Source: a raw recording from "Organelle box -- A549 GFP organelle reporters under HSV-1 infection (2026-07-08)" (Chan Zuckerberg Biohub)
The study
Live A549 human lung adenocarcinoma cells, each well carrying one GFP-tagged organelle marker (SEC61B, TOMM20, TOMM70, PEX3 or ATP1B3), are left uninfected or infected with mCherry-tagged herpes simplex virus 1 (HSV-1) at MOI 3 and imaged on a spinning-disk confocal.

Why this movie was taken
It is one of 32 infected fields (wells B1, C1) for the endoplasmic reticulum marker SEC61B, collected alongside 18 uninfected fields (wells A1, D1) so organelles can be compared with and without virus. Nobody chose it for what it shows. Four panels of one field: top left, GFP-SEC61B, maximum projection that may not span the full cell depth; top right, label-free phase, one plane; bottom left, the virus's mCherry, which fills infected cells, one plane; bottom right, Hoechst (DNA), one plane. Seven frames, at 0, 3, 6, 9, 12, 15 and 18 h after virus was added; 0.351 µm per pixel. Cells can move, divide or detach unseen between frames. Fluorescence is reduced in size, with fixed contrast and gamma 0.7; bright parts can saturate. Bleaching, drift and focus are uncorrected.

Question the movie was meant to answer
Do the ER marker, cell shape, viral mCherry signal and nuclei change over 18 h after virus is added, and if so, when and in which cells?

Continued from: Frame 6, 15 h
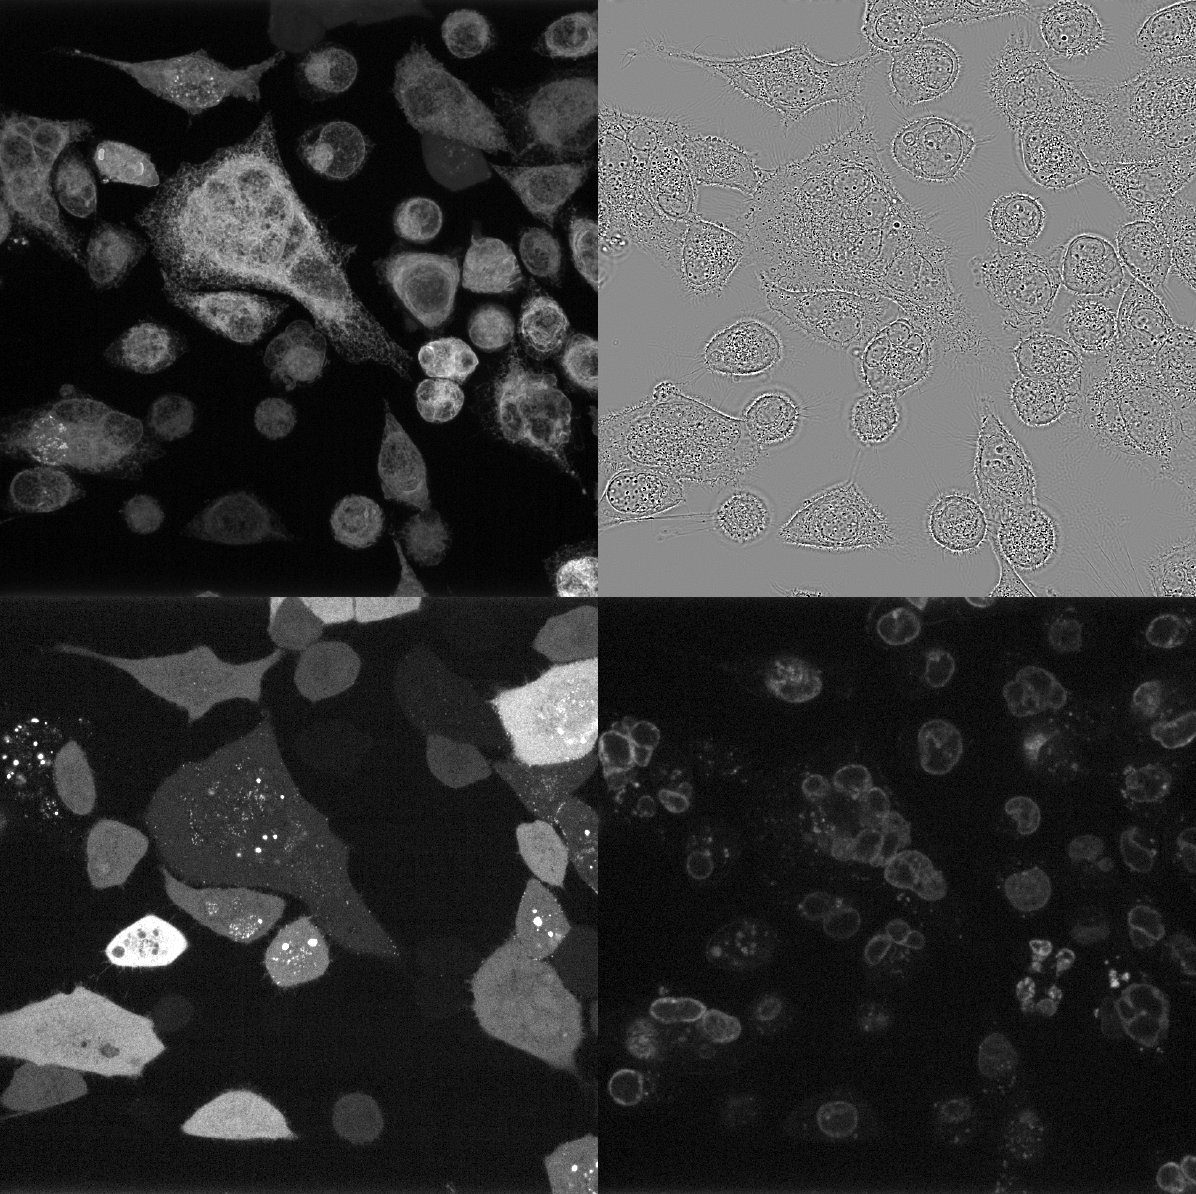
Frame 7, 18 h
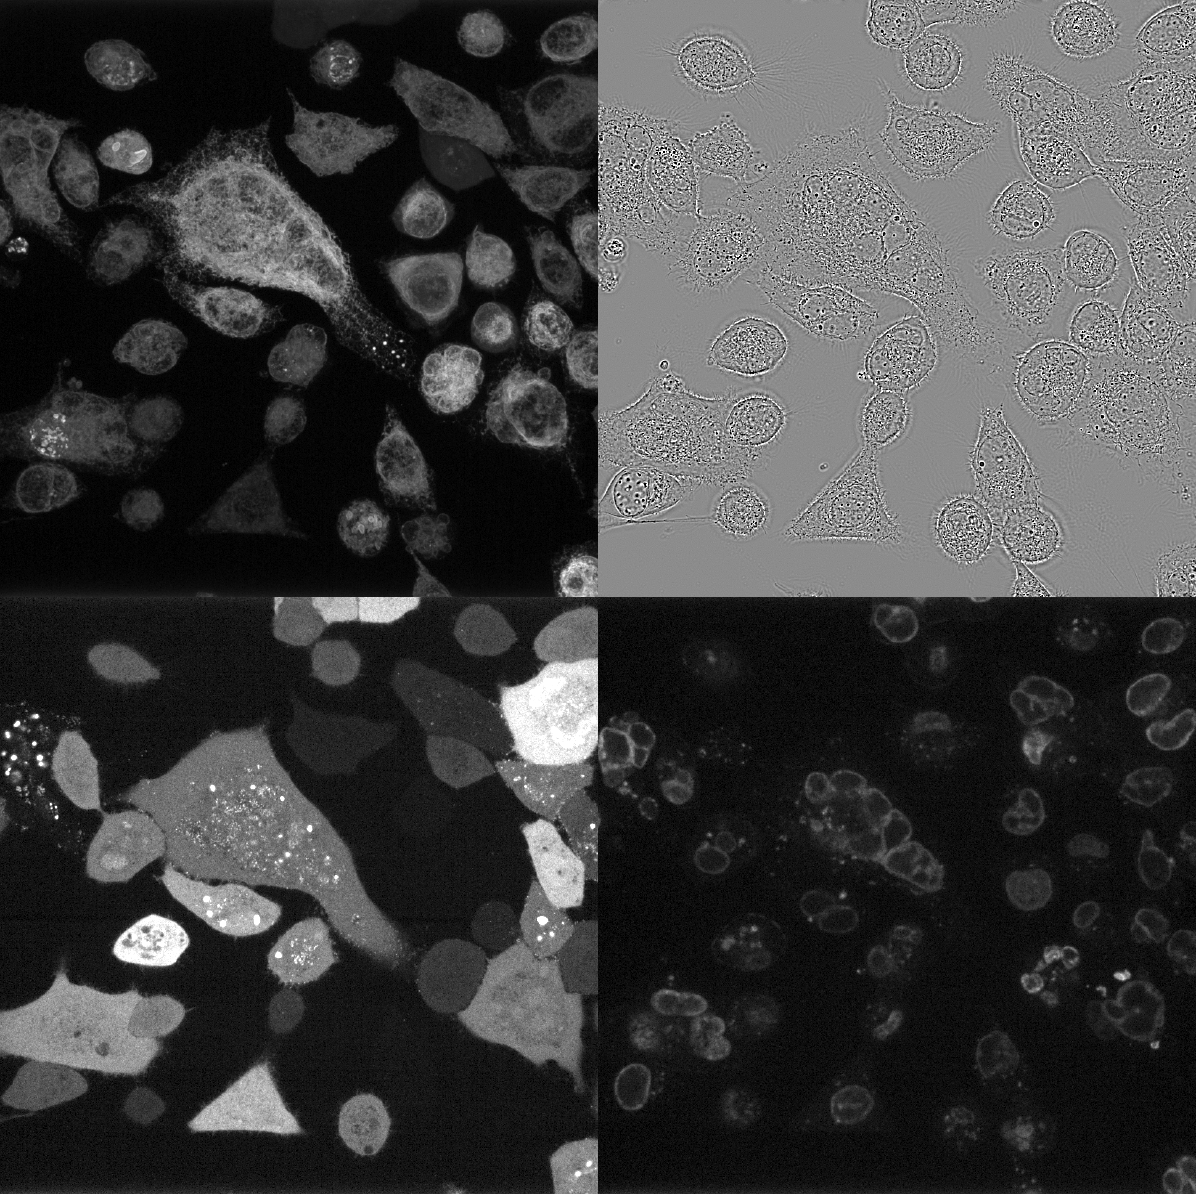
Viral expression is still climbing and cell-by-cell timing remains uneven. The syncytium's mCherry has brightened throughout and its perinuclear puncta have multiplied, while its nuclei stay clustered, supporting one shared, infected cytoplasm. Its ER stays extensive but has gained bright SEC61B puncta in the tapered end. In the cell beside it and the upper-right bright cell, mCherry is concentrated in patches over the nuclear region, possibly viral protein gathering in replication compartments.

Shape changes run both ways. The elongated upper cell has retracted into an oval trailing fibres, consistent with weakened adhesion. The larger rounded cell with an off-centre ER mass has respread and dispersed that ER while faintly mCherry-positive, so rounding and ER gathering are reversible.

The paired bright bodies are now one round cell, clearly though moderately mCherry-positive, with several small DNA bodies. Failed cytokinesis or refusion of the two halves could explain this. The small cell with SEC61B rings and rods still has them and is still mCherry-negative. Overall, ER remodelling is heterogeneous rather than a uniform collapse.

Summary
HSV-1 uses the nucleus to copy its genome and the ER to make its glycoproteins, so both organelles and the cell surface may change. At 0–3 h these A549 cells were mostly spread, with perinuclear ER, peripheral tubules and no detectable mCherry, although two bright-ER cells had probably fused by 3 h. By 6 h margins had retracted, while mCherry was at most a faint haze in two cells. At 9 h four cells clearly expressed mCherry; one of them was probably a fusion of a hazy cell with its negative neighbour. By 12 h about twenty were positive, and by 15–18 h most were, at very unequal levels. Many nuclei then showed DNA drawn into rims, as expected if replication compartments displaced host chromatin. Between 9 and 15 h interior cells became a probable syncytium with shared cytoplasm and clustered nuclei, presumably through viral glycoproteins. Its ER stayed extensive. Elsewhere the ER compacted as cells rounded, gained SEC61B puncta, or kept its mesh. One rounded cell respread by 18 h, so rounding was not always terminal.

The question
Largely yes. mCherry is clearest: absent at 0–3 h, a trace at 6 h, unequivocal at 9 h, widespread by 15–18 h. Cell area began to fall by 6 h, mostly in cells without detectable mCherry: SEC61B-labelled cells covered about 69% of the field at 3 h, 61% at 6 h, 48% at 9 h and 37% at 18 h. Two other infected fields, from both wells, also shrank, whereas three uninfected fields from two wells spread throughout (for example 50% to 79%), so retraction goes with the virus-treated wells even before the reporter. Clear chromatin rims were scored from 12 h and in about half of nuclei by 15–18 h, against at most about one in eight in uninfected fields. One mCherry-negative cell kept fairly even DNA, but another had a rim while barely positive, so nuclear change can precede the reporter. Hoechst also dimmed without virus, so dimming alone is not informative. SEC61B changed unevenly: puncta were clearest at 15–18 h in positive cells, but bright SEC61B rings and rods also arose in a negative cell, and there was no uniform collapse. Bright SEC61B bodies also appear in dividing uninfected cells, so they are not virus-specific. Pre-existing lobed nuclei and three-hour gaps still limit single-cell timing.

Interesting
1. Fusion starts early and is selective. Two cells probably merged by 3 h, before any mCherry, and the later syncytium excludes mCherry-brighter neighbours while starting with dim diffuse mCherry. Fusion may depend on receptors, contacts or incoming virions rather than viral output, or may dilute the reporter. The late fusion is likely, the 3 h one less certain; the cause is unknown. Test with membrane dyes, faster imaging, gB/gD-blocking antibodies, a block on viral protein synthesis and sequencing the virus for known syncytial mutations.

2. SEC61B puncta in the large early-positive cell at 15–18 h lie mostly over one of its nuclei, and late puncta in two other infected fields also sit mainly over nuclei, which uninfected fields do not show. Those in the syncytium's tapered end do not, and mCherry puncta there do not match them. They could be remodelled nuclear envelope, ER whorls, ER-phagy or tagged-protein aggregates. The puncta are clear; their identity is unknown. Test with electron microscopy, lamin and a second ER marker, and LC3 or LAMP1.

3. The multinucleated cell at the outer edge carries bright mCherry puncta at 15–18 h but almost no diffuse mCherry. It may have engulfed material from infected neighbours, or broken down its own reporter. Low confidence. Test with LAMP1, viral ICP4 staining and mixed reporter-positive and reporter-negative cultures.

